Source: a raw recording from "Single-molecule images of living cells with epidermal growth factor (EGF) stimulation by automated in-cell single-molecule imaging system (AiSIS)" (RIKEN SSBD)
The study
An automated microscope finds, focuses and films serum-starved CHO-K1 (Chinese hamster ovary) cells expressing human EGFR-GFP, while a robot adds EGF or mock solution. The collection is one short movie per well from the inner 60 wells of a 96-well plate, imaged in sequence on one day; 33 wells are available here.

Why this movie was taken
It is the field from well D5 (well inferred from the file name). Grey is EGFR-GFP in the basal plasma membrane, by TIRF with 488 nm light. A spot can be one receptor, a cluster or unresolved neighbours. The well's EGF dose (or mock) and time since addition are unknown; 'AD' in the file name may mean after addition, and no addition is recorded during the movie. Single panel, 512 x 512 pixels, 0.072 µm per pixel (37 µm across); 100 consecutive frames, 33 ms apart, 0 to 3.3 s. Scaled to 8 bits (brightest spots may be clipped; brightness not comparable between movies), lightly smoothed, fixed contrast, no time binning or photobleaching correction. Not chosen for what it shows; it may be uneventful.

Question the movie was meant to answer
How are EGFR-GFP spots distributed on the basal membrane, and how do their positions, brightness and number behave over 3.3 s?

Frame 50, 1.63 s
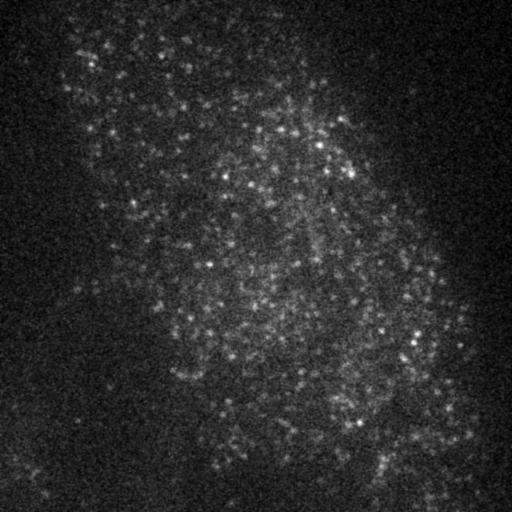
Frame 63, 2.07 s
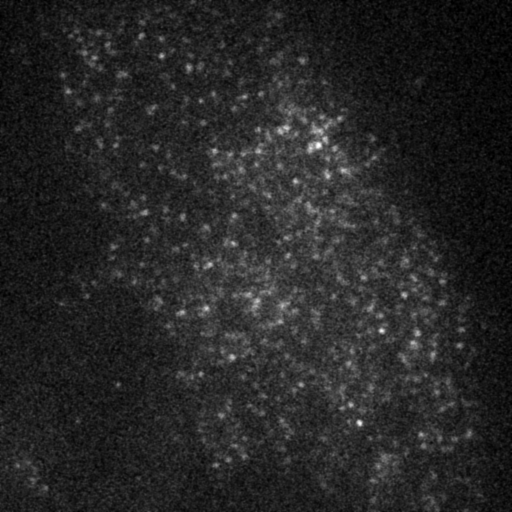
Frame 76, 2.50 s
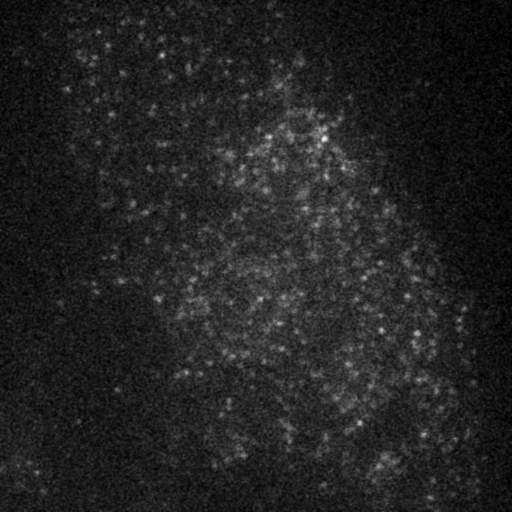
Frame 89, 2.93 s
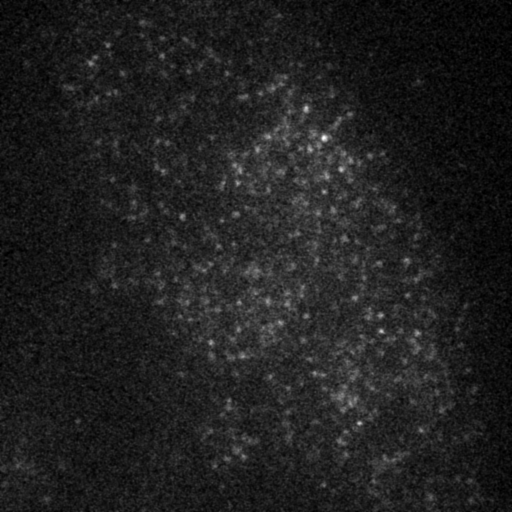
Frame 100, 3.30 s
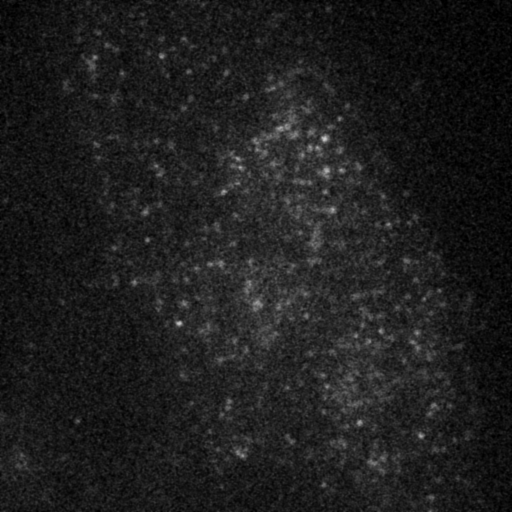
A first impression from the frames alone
A standing oblique line of receptors bounds the margin patch. Seen: near 2.33, 2.53, 2.73, 2.80, 3.10, 3.20 and 3.30 s, receptors line up on what looks like the same oblique line, roughly 3 µm long by eye, while individual spots on it change. A fainter arc is there near 2.23 s. My summary called the rows at 3.30 s and the ring at 2.50 s brief; the contact sheets suggest one border sampled repeatedly for about 1 s. Established: actin bundles, membrane ridges and adhesion borders can align or confine membrane proteins. Inference: the patch may be a compartment with a real edge, or a fold or contact boundary where more membrane enters the evanescent field. A line whose occupants change while it stays is not expected from free diffusion.

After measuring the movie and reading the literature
Faint standing ridge of receptors, cause untested
In one cell, a slanted line about 3 µm long stays slightly richer in receptors throughout a 3.3-second movie, probably because of the shape of the membrane there, but nothing shows that it is a barrier or the edge of a compartment.

What could not be run comes first: there is no second movie, no membrane dye and no actin marker, and too few tracks (7) to test a barrier. Position-jitter tests, which the reader named as the refutation, came out against the claim: spots on the line are no more aligned than jittered spots. They are weak for short rows, finding 8 injected tracks in only 47% of trials.

What is seen: one oblique line, about 3 µm long, in one cell. Its position holds within 0-2 px in 11 of 12 tested frames and 4 px in the other, though its angle swings by 24 degrees. Drift is at most 0.3 px.

Slow and immobile EGFR are known in this system, so a few lasting spots could make a lasting row. Three long-lived beads do supply much of what the eye sees. To ask whether anything lies beneath them, I measured the dim 30th percentile along the line. In frames 68-100 none of 200 random places matched it under the same search. Those frames selected the line, so the fairer test is the place fixed late and measured in frames 1-33: 0.37% of 2950 random lines match, or 7 of 200 with search. Masking all 506 tracks of 20 or more points barely changes this. Masking every track of 3 or more points weakens it to 4.0% early. A blind scan of the whole field finds the line again, sixth of 15, and 5 of those 15 also stand out early.

So the line stands, but it is not special to frames 68-100: it is present from the start. Averaging and bleaching make it easier to see; averaging could also draw a line from persistent untracked receptors, which the held-out test cannot remove. A fixed illumination pattern is unlikely but not excluded.

The claim that occupants change is partly right: bead patterns match between neighbouring windows (0.89) and less between early and late ones (0.08-0.56). The border claim is weak. The line exceeds both sides, with inside only 20-35% above outside late and 8-20% earlier. Motion on it is not directed.

A ridge brighter than both sides fits a membrane fold or contact line best (about 50%, inferred), against chance (30%) and actin templating (15%). Nearest opened paper: actin-dependent fibre-like membrane patterns in TIRF; membrane topography is known to mimic protein enrichment. What is left as new is a single EGFR example.

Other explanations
1. Chance alignment of slow or immobile EGFR spots on the shoulder of a bright patch, about 30%. For: jitter tests, long-lived beads, the fall of early contrast under strict masking. Receptors too dim or too dense to track could persist from early to late frames and imitate a ridge. Against: held-out and masked contrast.
2. Actin-aligned receptors or a diffusion barrier, about 15%. For: known for other membrane proteins. Against: no directed motion on the line, lag-2 along/across 1.07 (0.72-1.54) against 0.95 (0.78-1.14) nearby, 7 tracks; crossings 1 of 6 on the line and 0-1 at parallel offsets, too few to test a barrier.
3. Illumination fringe, fixed camera pattern, drift or clipping, about 5%. Drift and clipping excluded. Relative contrast of a purely fixed pattern should be constant; it varies 0.11-0.36 without trend, which argues against but does not exclude it.

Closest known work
Nearest opened: PMC13113970 (passages): TIRF of GPI-anchored GFP and an inner-leaflet probe shows actin-dependent fibre-like patterns, without slowed GPI diffusion. Same: standing linear enrichment near the membrane. Differs: not EGFR, has an actin marker and drug tests. DiI was homogeneous there, so that paper favours templating over topography. 
PMC11217499 (passages): folds and filopodia make random membrane proteins look clustered. Same: proposed cause. Differs: membrane marker, no standing EGFR line. 
PMC7344305 (passages): ErbB2 quantum-dot chains at 36 nm spacing in actin-rich ruffles of fixed SKBR3 cells; finer scale. 
PMC6076334 (passages): same system, slow and immobile EGFR; no line. 
PMC5500227 (abstract only): actin fences confine proteins transiently. 
Left as new: only that one such line is seen with EGFR-GFP in one CHO-K1 cell.

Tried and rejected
My first reading, chance alignment at 65% and 'not real', was rejected after the masked and held-out tests. A check returned no output and was rerun lighter as a check. Three-window line filter: the line scores 0.279 with 0.5% of centres higher, and 1.0% and 2.1% in earlier windows; other rows are stronger. Frames 97-100 beat 60 of 60 random places but were picked after seeing them. The neighbouring upper row is not distinguished from jitter (p = 0.11), and the nearby lines at (267,90) and (288,75) do not stand out early. The masked profile in a check covered only two tracks. Fraction of the line above both flanks is 0.51-0.85 in nine windows against 0-0.43 for parallel controls, but its orientation was chosen on the line.

